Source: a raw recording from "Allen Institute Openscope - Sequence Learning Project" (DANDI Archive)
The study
Head-fixed mice on a running wheel passively watched three 2 s greyscale natural movie clips (A, B, C) while multi-plane two-photon microscopy imaged four visual cortical areas at two depths each. Random-order sessions came before and after training on the fixed sequence A-B-C. The study asks whether cortical neurons come to predict a learned sequence, and whether this is common to several areas.

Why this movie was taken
It is one of many recordings, an excerpt of a training session (repeats 211-221 of 500, 21 min in; 3 earlier training sessions on record). Awake female mouse 703102, 142 days old, Cux2-CreERT2;Camk2a-tTA;Ai93; anteromedial visual cortex (AM), 263 µm deep. GCaMP6f in upper-layer excitatory neurons brightens when a cell fires. Left: fluorescence. Right: the same field as dF/F against each pixel's median in this clip, 0% (black) to +69% (white), so steady activity is hidden; flickering speckle is noise. It runs 0 to 59.32 s, 142 frames, about 0.42 s apart, each averaging 4 raw frames; 1.21 µm per pixel. Clips run back to back: C starts at 0.8 s, A at 2.8 s, B at 4.8 s, each again every 6 s; the movie opens during B. Recorded running speed is 0 throughout. Motion-corrected by the authors; smoothed; single plane.

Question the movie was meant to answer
Which cells, if any, change brightness, when, and does this bear any relation to the clips or their order?

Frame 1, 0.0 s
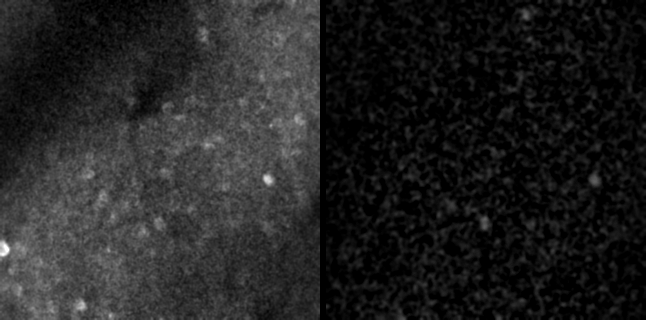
The system is a sheet of upper-layer excitatory neurons in AM, a higher visual area, and it is mostly quiet as the movie opens, about 1.2 s into clip B. These pyramidal-type cells integrate input from V1, thalamus and other cortical areas with local recurrent and inhibitory signals. When one spikes, calcium enters through voltage-gated channels and GCaMP6f brightens, then fades over several hundred milliseconds, so each 0.42 s frame reports recent bursts better than single spikes. The dim haze between somata is probably neuropil, the mesh of dendrites and axons, and the broad dark band is probably the shadow of a surface vessel.

The experiment asks whether repeated A-B-C exposure makes cells respond to a particular clip, or anticipate the next one. In other work, upper-layer visual neurons fire sparsely to natural movies, and that fits here: only about three soma-sized spots rise modestly above their own medians, the clearest being an isolated bright cell far from the vessel shadow. The bright cell at the field's edge shows no clear rise, so its brightness is near its usual level, from steady calcium or high indicator expression. One frame cannot tie these cells to B; that needs recurrence every 6 s. The mouse is stationary, so changes in running cannot explain the activity.

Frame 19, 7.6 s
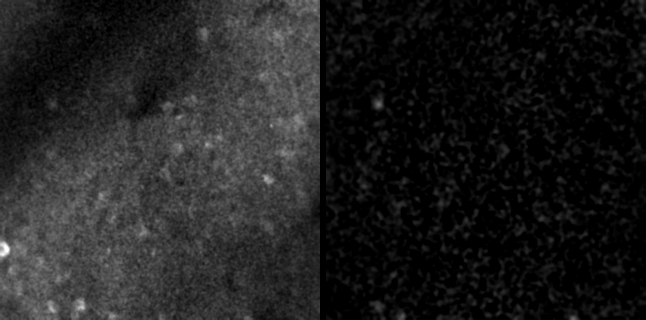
Activity passes between small, largely different sets of neurons instead of rising across the whole sheet, as expected from sparse coding in upper-layer cortex. One central cell, already slightly raised late in B, is saturated as C begins at 0.8 s and still at 1.3 s, the interval's strongest burst, with a weaker rise in a nearby cell. A cell at the field's edge also rises late in B, at 0.4 s.

A different central pair then fires around A's onset. The neuron nearer the vessel shadow is clearly raised at 2.5 s, about 0.3 s before A, and saturates at 2.9 s, when its partner, about 38 µm away, brightens; the partner peaks at 3.4 s as the first fades. Both are quiet by 4.2 s. A cell within the shadow rises during A, a shadow-edge cell about 1.1 s into B, and three near the bottom edge late in B. Such brief rises probably reflect short spike bursts driven by coincident visual and recurrent input, then cut short by inhibition and adaptation.

The first C responder is quiet 0.8 s into the next C, when a different cell, in the shadow, is modestly active. The pair's early member could anticipate A or respond to the end of C, but one occurrence cannot separate these from spontaneous firing.

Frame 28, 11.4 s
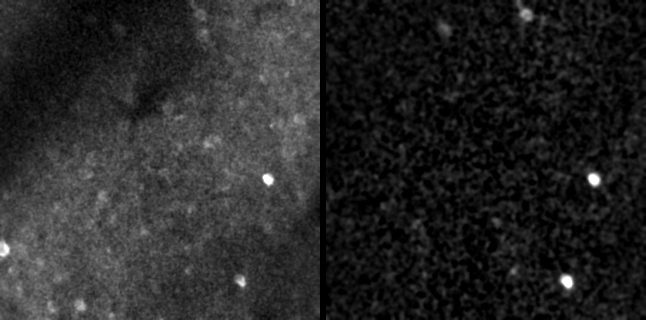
The sheet moves from near silence late in C to a second burst of the central pair at A's onset, followed by stronger firing in other cells. The member nearer the vessel shadow saturates at 8.8 s as A begins; its partner, only faint then, saturates by 9.3 s with weaker rises in a lower neighbour and a cell farther below. These are the same two somata, in the same order, as around the first A, and neither is the cell that fired early in C. Repetition one cycle later is the first hint of locking to the sequence. Recurrent excitation could link the pair, but so could shared input.

The isolated cell fires strongly about 1.3 s into A, and its processes brighten too, probably as back-propagating spikes open dendritic calcium channels. The processes dim by 10.9 s while the soma stays bright, consistent with faster calcium clearance in thin dendrites. The saturated display cannot separate slow decay from renewed firing. A lower cell rises weakly early in A, fades, then bursts at 10.5 s, late in A, and stays bright into B.

The isolated cell was also active in the opening B, but this burst began in A, so it is not evidence of B preference or prediction.

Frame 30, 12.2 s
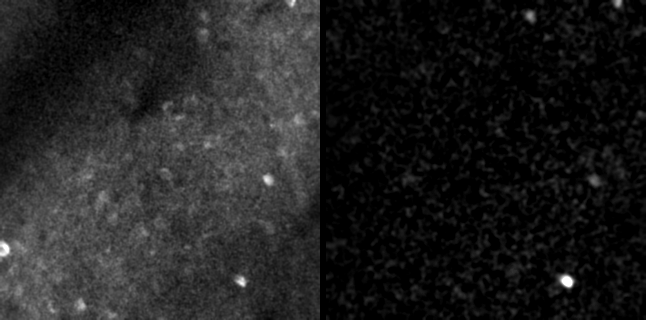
The isolated neuron has probably stopped or greatly slowed its firing, while the lower cell keeps its calcium high through the middle of B. The isolated soma drops from saturation at 11.4 s to a faint residual by 12.2 s. That is about the pace expected as pumps and exchangers clear calcium and GCaMP6f releases it. The lower soma stays saturated throughout, which suggests further spikes or a larger initial burst.

A cell at the edge of the vessel shadow stays modestly active, one inside the shadow fades, one at the field's side edge is active only at 11.8 s, about 1 s into B, and one at the upper edge brightens by 12.2 s. The tissue stays still sideways to within half a micrometre, so these edge signals are probably firing, though a slight focal change is harder to exclude.

This moment matches the phase of B at which the movie opened. The isolated cell is again above its median, but now only as the tail of a burst begun in A. Its opening signal could likewise have been leftover calcium, which further weakens the case for a B response.

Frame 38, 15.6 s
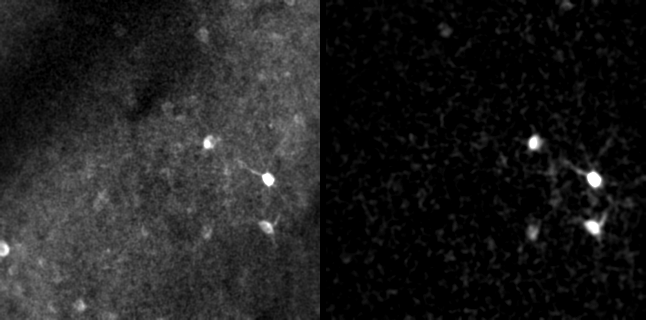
The sheet goes almost silent through C, then the central pair fires around A's onset for a third consecutive cycle, in the same order. The lower cell fades sharply by 12.6 s and is gone by 13.5 s, so its burst has ended. The member nearer the vessel shadow is faintly raised at 13.9 s, quiet at 14.3 s, then strongly lit alone at 14.7 s, about 0.1 s before A. It is already fading at 15.1 s, when its partner saturates. The isolated cell is rising at 15.1 s and saturates by 15.6 s, when a cell just below it also lights up strongly and another rises faintly. Their processes brighten too, again probably from back-propagating spikes.

Three successive recurrences make clip locking likelier than spontaneous co-activation, at least for the pair. The isolated cell joined the second and third A but not the first, and is now earlier by about 0.9 s, so it is less tightly tied. The leading neuron again fires before A could easily drive it, so it either anticipates A or responds to the end of C; its near silence at 14.3 s rules out a steady build-up.

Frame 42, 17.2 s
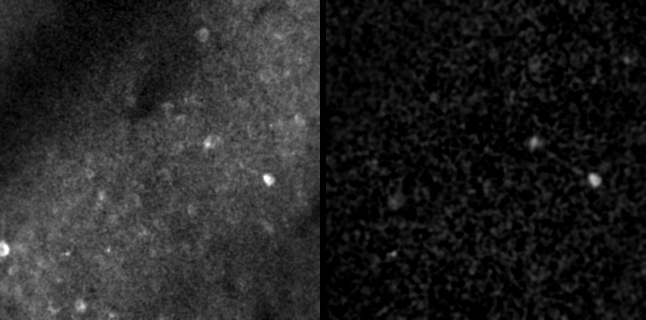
The A-phase burst is ending cell by cell, and the sheet is nearly quiet as B begins at 16.8 s. The pair's second member and the cell below the isolated one fade sharply by 16.0 s, while a separate lower cell, only faint before, peaks then, about 1.2 s into A, and drops by 16.4 s. The group was therefore staggered, not synchronous, probably reflecting different clip features or activity passing through recurrent connections. The isolated cell's processes clear by 16.0 s, but its soma dims over the next 0.8 s, as expected from slower somatic calcium clearance after a stronger burst.

At 17.2 s, 0.4 s into B, the pair's second member is modestly raised again and the isolated cell is rising once more, which suggests a few new spikes. The background also rises by about 2% across the field, as in both earlier Bs, while the tissue stays in place. Visually driven neuropil or stray display light is therefore likelier than a focal shift. Unlike the previous cycle, no cell here fires strongly in early B, so a B response has no new support.

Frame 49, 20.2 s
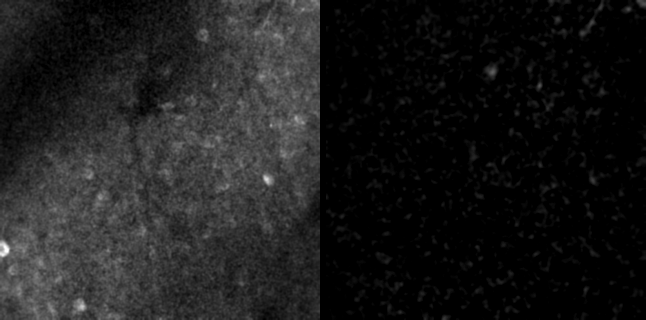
The isolated neuron fires a second strong burst about 0.9 s into B, then goes quiet. At 17.7 s its soma saturates and several processes light up, so its rise at 17.2 s was probably the start of this renewed firing. The processes clear within one frame, while the soma returns almost to its median over about 2 s, again suggesting slower somatic calcium clearance. The same cell was already fading at this phase of the previous B, so bursts in both A and B argue against a response to one clip. The central pair's smaller signal fades by 18.1 s.

An edge cell rises briefly at 18.5 s, late in B; the same cell rose at this phase of the opening B, a first hint of late-B locking. As C runs, activity passes to a cell in the vessel shadow, faint at 18.5 s, peaking about 1 s into C and fading by 20.2 s. The shadow cell active early in a previous C lies well over 100 µm away, and the last C was nearly silent, so this is not yet a recurring C response.

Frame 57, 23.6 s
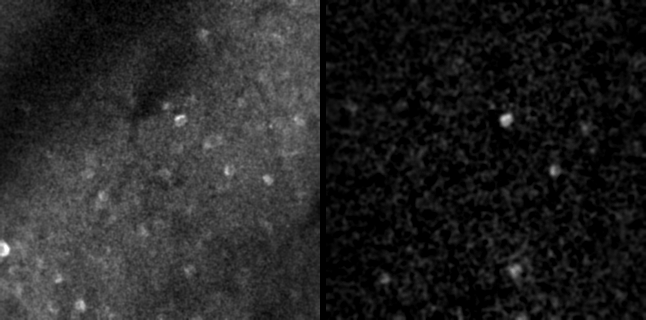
The central pair fires around A's onset for a fourth consecutive cycle, so its locking to the sequence is becoming clear. The member nearer the vessel shadow is already raised at 20.6 s, about 0.2 s before A, and saturates at 21.0 s as its partner joins. Both are still bright at 21.5 s and nearly dark by 21.9 s, implying a brief burst. This is the third cycle in which the leading neuron rises just before A. That fits anticipation, but a response to C's last images would look the same, because A always follows C here. The isolated cell's large A bursts have no clear counterpart this time, so other members vary between trials.

A lower cell far from this pair is then briefly active late in A. As B begins, a neuron at the vessel shadow's edge starts to rise and fires strongly by 23.6 s, with weaker signals in three others, including the lower neighbour of the central pair, against a raised background. The same shadow-edge cell rose about 1.1 s into the B at 4.8 s but not in the next two, so B tuning remains tentative.

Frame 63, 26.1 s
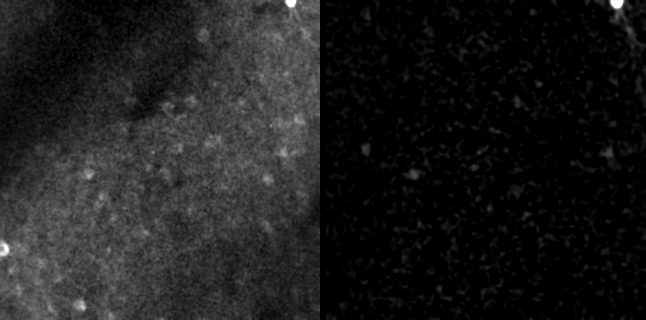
The B-phase burst ends and firing moves to a different neuron during C. The shadow-edge cell saturates 1.2 s into B, then fades to near its median over about 1.2 s, as expected when spiking stops and calcium clears. The weaker lower cell peaks with it but is gone within a frame. The shadow-edge cell also fired in the first full B but not in the next two, so a B preference is possible but unreliable. The edge cell that rose late in two earlier Bs is faintly raised again as B ends.

Two puncta much smaller than somata brighten just after C starts, probably dendrites or axons crossing the plane. A neuron at the field's upper edge then rises and saturates by 1.3 s into C, with a branching process lit. That process and the stillness of the tissue make a real burst likely. The same upper-edge cell was active in an earlier B, so it is not tied to one clip. The vessel-shadow cells that fired in earlier Cs, which were different cells, show no clear rise, so a C response there has no support.

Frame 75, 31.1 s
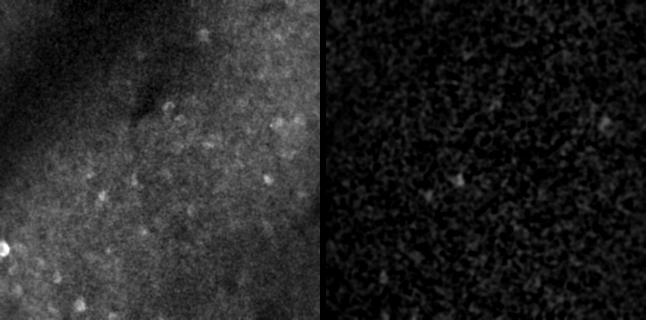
The central pair fires around A's onset for a fifth consecutive cycle, now with the isolated neuron, strengthening the case for locking to the sequence. All three are raised by 26.9 s, only 0.1 s into A, though all were near baseline 0.3 s before A. Visual delay and GCaMP's rise time leave little room for a response to A itself, so firing may have begun in C's last moments, either anticipating A or responding to C's last images. The pair's leading member is quiet by 27.8 s, while its partner and the isolated cell persist and a lower neighbour between them joins at 27.3 s.

Activity then moves on: a shadow-edge cell late in A, a cell above the isolated one early in B, and a lower cell that saturates 1.5 s into B and is nearly dark by 31.1 s. The shadow-edge cell adjoins the previous B responder but is a separate soma, so it says nothing about that cell's tuning. The upper-edge cell fades, brightens again at 28.2 s, then nearly vanishes, probably a second burst since the tissue stays in place.

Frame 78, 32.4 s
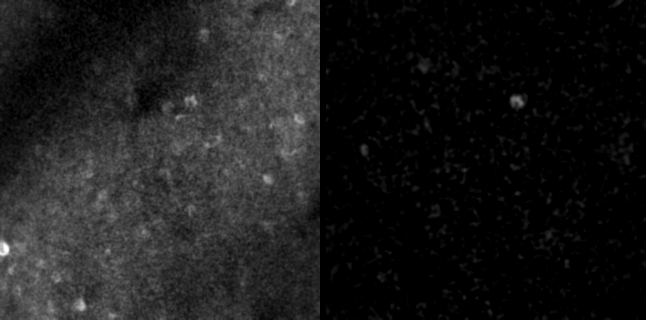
Firing in C again passes to a few neurons, mostly in and around the vessel shadow, while the central group falls quiet. A cell at the field's edge within the shadow is bright only at 0.8 s into C, as a neuron beside the shadow rises weakly. Its close neighbour then fires the strongest burst, appearing at 1.2 s and already dimmer at 1.6 s, along with a weaker cell at the shadow's far margin. The fading soma looks like a ring, as expected because GCaMP6f is largely excluded from the nucleus. The rapid dimming suggests a short spike burst.

Different shadow cells were active around 1 s into earlier Cs. The strongest cell here showed only a faint rise at this phase of one of them, so a repeatable C response has little support. The background falls by 32.4 s, back toward the low level it also shows late in earlier Cs. With A 0.4 s away, the pair's leading neuron was only faintly raised at 32.0 s and is back at baseline, so any anticipation must begin later.

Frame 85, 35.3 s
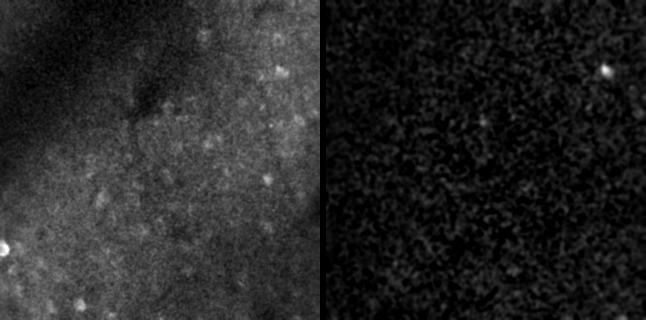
The central group is active around A's onset for a sixth consecutive cycle, though weakly, so the locking recurs while its strength varies. As A begins at 32.8 s, the leading neuron is faintly raised; its partner peaks at 33.2 s, and a lower neighbour rises modestly at 34.1 s, so the order is kept even in a weak cycle. A separate lower cell brightens more at 33.2 s, then vanishes within a frame, so its burst was brief. The faint signal at onset leaves anticipation possible but adds little support. One cell nearer the vessel shadow and another far from it are also active at 33.7 s, and firing is sparse by late A.

A neuron far from the vessel shadow, quiet at 34.5 s, fires strongly by 34.9 s, only 0.1 s into B, and stays bright at 35.3 s. That is early for a visual response to B, so firing may have begun at A's end. A cell near the shadow brightens with it but is already fading. The field-wide background also rises, as in every earlier B, while the tissue stays in place; visually driven neuropil or stray display light is likelier than focal shift.

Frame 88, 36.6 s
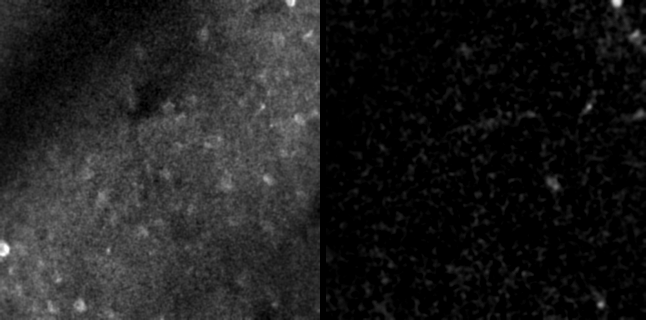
Activity in B passes through several cells in turn, with no shared B burst. The neuron that fired as B began dims by 35.8 s and is nearly back to its median by 36.2 s, so calcium is clearing after a short burst. A cell at the field's side edge peaks 1.0-1.4 s into B and fades by 36.6 s; the same cell fired 1 s into an earlier B, so it may loosely prefer mid-B images. A weaker cell near the vessel shadow persists until 36.2 s. A lower cell, with a short process lit, peaks at 36.2 s, and a more central soma rises modestly by 36.6 s.

Two cells near the field's upper margin are active at 36.6 s, 1.8 s into B. One, the upper-edge neuron, saturates; it has been active late in B twice but also in C and A, so it is not clip-specific. The other is dimmer but has now risen at the end of four Bs, clearly at 0.4, 18.5 and 36.6 s and faintly at 24.8 s, so it is the better candidate for a late-B response. Thin processes also appear faintly as the background falls, probably active dendrites or axons.

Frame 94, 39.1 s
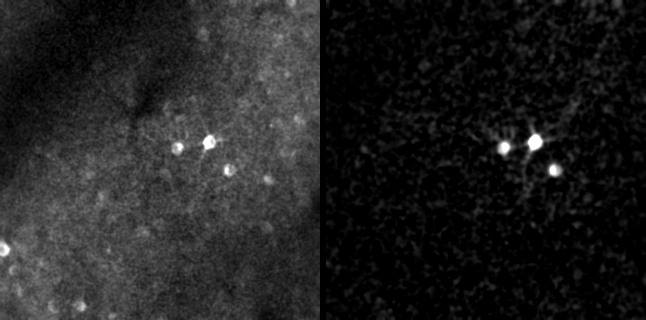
The central group fires around A's onset for a seventh consecutive cycle, this time in one of its strongest bursts, so its locking to the sequence gains weight. The leading neuron, quiet at 38.3 s, is clearly raised with a short process at 38.7 s, about 0.1 s before A. It saturates with its partner and the lower neighbour by 39.1 s, and the partner, brightest of the three, has several lit processes, again suggesting back-propagating spikes. This is the fourth cycle in which the leading neuron was caught rising before A. That fits anticipation, but a response to C's last images would look the same, and the frame's 0.42 s average may include A's first moments. The other two join afterward, so recurrent drive or A itself could have recruited them.

During C, two cells away from this group fire briefly at 37.4 s, and the upper-edge neuron fades. After near silence, two vessel-shadow cells are active at 38.7 s and gone by 39.1 s. That is later than the earlier shadow activity around 1 s into C, leaving a consistent C response doubtful.

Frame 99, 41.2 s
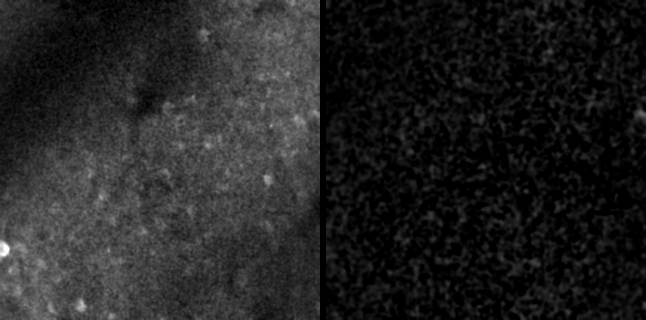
The central group's burst ends one cell at a time, and the sheet is almost silent as A gives way to B. The member nearest the vessel shadow drops from saturation to a trace by 39.5 s, so its spiking was brief. The lower neighbour becomes stronger at that time, 0.7 s into A, so it probably kept firing after A began, while the brightest cell's processes clear ahead of its soma. Both remaining somata fade through 40.0 s and are back near their medians by 40.8 s. This staggered end suggests each cell has its own drive, from A's images or local recurrent input.

A thin process far from these somata is lit at 40.0 and 40.4 s, probably a dendrite or axon of a neuron outside the plane.

At 41.2 s, 0.4 s into B, the background rises by about 2% again, as in every earlier B, and the side-edge cell seen in two earlier Bs brightens faintly. With the tissue steady, the recurring timing points to neuropil driven by B, or to stray light from the display, over chance focal shift.

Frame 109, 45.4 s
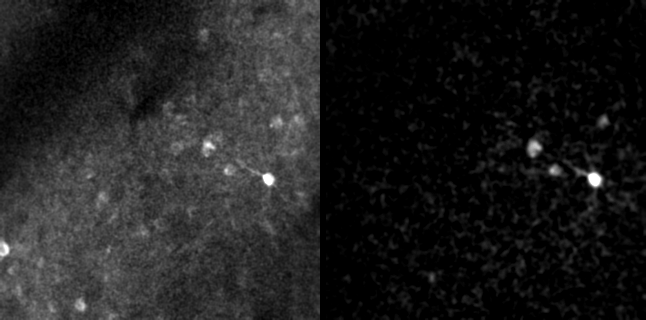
The central group fires around A's onset for an eighth consecutive cycle, but this time without its leading neuron. That cell stays near baseline, and nothing in the group is raised at 44.6 s, 0.2 s before A. Its partner rises faintly at 45.0 s and more by 45.4 s, when the isolated neuron is saturated, with a process lit, and the lower neighbour and a fourth cell are modestly active. The partner therefore does not need the leading neuron's burst, and its timing fits a response to A itself. The isolated cell's return shows that membership varies from trial to trial.

B brings its own recurrence. The side-edge cell saturates 0.9 s into B, its third clear burst near that phase. A different edge cell follows 1.7 s into B and stays bright as C begins; it has now risen at the end of five Bs, so late-B locking of this one cell gains support. The upper-edge neuron that fired in C and A is silent. Cells near the vessel shadow join, and one more central soma, faint at the end of B, saturates 0.1 s into C and fades before the sheet falls silent.

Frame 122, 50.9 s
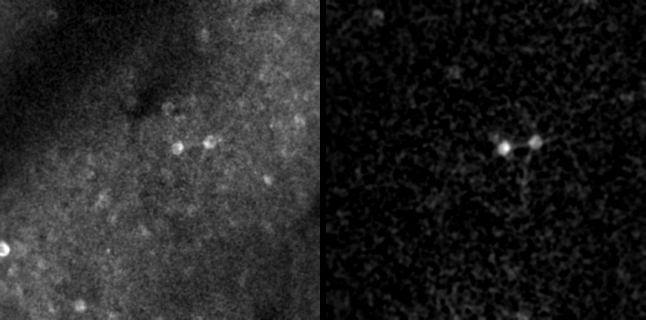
The central group fires around A's onset for a ninth consecutive cycle. The leading neuron and its partner, with their processes, are lit at 50.9 s, 0.1 s into A, though both were quiet 0.3 s before it. Firing therefore began very close to A's onset, from C's final images, from anticipation, or as a fast response to A. The leading neuron was absent in the previous A and the isolated neuron is silent now, while the partner has fired every time, so a constant cell is joined by variable ones.

The isolated cell's A burst stayed saturated until 46.7 s, then cleared through B. The lower neighbour, only modestly active in A, saturates again 0.7 s into B and is dark by 49.2 s, so it is not strictly tied to A. The side-edge cell brightens then too, its fourth B. The late-B edge cell rises at 48.4 s and saturates at 48.8 s just as C begins, the second strong burst in a row at this boundary. During C, a cell deep in the vessel shadow fires by 0.4 s and fades slowly; it was not seen in earlier Cs, so it does not support a repeatable C response.

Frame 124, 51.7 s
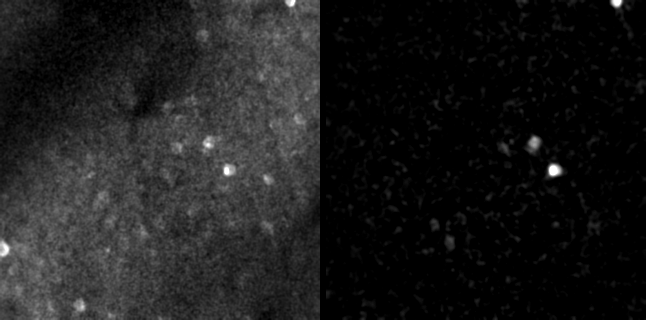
The central group's activity passes from cell to cell during the first second of A, so its members share a time window but peak in turn. The leading neuron, nearest the vessel shadow, is brightest at 50.9 s and then fades. Its partner saturates at 51.3 s, 0.5 s into A, and is dimming by 51.7 s. A lower neighbour, quiet at 50.9 s, appears by 51.3 s and saturates by 51.7 s, so it probably began firing after A started.

The same order appeared around 39 s, and the leading neuron has risen before its partner, or together with it, in all eight cycles in which it fired. A repeated order suggests that each cell responds to a different moment of the C-to-A passage, or that recurrent input recruits them in turn; the partner's firing without the leader one cycle ago argues against a simple obligatory chain.

The upper-edge neuron saturates at 51.7 s with a thin process lit, so this is probably a real burst. It has now fired in A, B and C, unlike the separate edge cell that keeps rising at the end of B.

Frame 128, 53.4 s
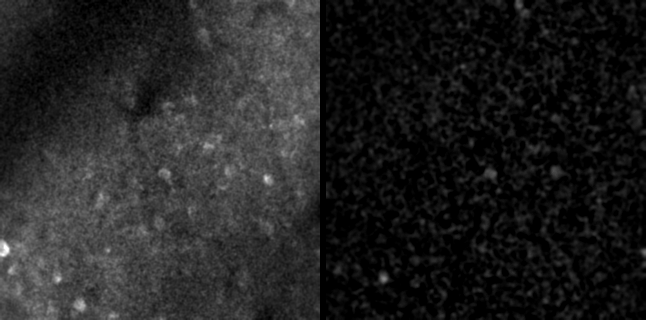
The central group falls silent within A, and firing passes to other scattered cells around the change to B. The lower neighbour drops sharply by 52.2 s and is near baseline by 52.6 s, so its burst was brief; its faint return 0.6 s into B may be a few new spikes. A lower cell is active only at 52.2 s, then a shadow-edge cell late in A. Two more cells, one near the central group and one near the bottom, peak 0.2 s into B and soon dim. Such early peaks leave little time for a response to B, so late-A drive is as likely.

The field's upper edge holds at least two active cells: the upper-edge neuron fades as another, well over 100 µm away, saturates through late A. They stay distinct in position, so the upper-edge neuron's firing in several clips belongs to one cell.

The background is already slightly up at 52.6 s and reaches about 2% by 53.4 s, as in every earlier B. That clip-locked rise fits neuropil driven by B or stray display light better than focal shift.

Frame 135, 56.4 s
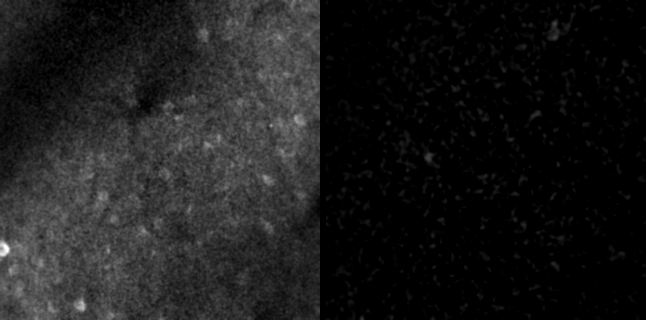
Mid to late B brings another relay of short bursts, and then the sheet goes nearly silent through C. The central soma that was faintly raised at 53.4 s saturates 1.1 s into B with a short process lit, so its weak signal was probably the start of this burst. It fades steadily by 54.7 s and is gone by 55.5 s. It is not the lower neighbour that fired in the previous B but a separate cell about 76 µm away, with no comparable burst in earlier Bs. A lower cell fires with it but is almost dark one frame later.

The late-B edge cell rises at 54.3 s and saturates at 54.7 s, just before C, its third strong burst in three consecutive cycles at this boundary. Counting its weaker rises, it has been active as B ends in most cycles, which makes it the clearest clip-locked cell outside the central group. Late-B images or anticipation of C could drive it. The vessel-shadow cells show no clear burst in C, which again weakens a C response. At 56.4 s only two faint spots remain, and the central group shows no build-up 0.4 s before A.

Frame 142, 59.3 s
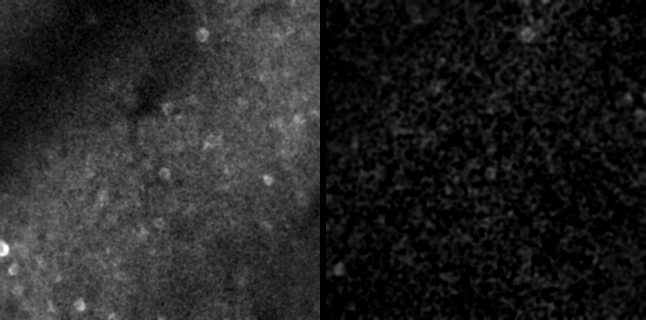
The central group becomes active around A's onset for the tenth time in ten cycles, and firing again passes from cell to cell. As A begins at 56.8 s the leading neuron is only weakly raised, beside a brighter cell about 45 µm away that had not taken part before. The partner peaks at 57.2 s, when the lower neighbour, edge cells and a lower cell are also active. The partner fades as the lower neighbour saturates by 58.1 s, 1.3 s into A, then clears. This is the same order as around 39 and 51 s, which probably reflects different images or recurrent drive.

A shadow-edge cell rises late in A, and several scattered cells rise modestly 0.1 s into B, too early for much response to B, then mostly fade by 59.3 s.

Overall, the clearest relation is at the C-to-A change: the partner fires within the first half-second or so of A in all ten cycles, the leading neuron in nine and usually first, the lower neighbour more variably. One edge cell is locked to the end of B. With order fixed, the movie alone cannot separate anticipation from responses to late C or early A.

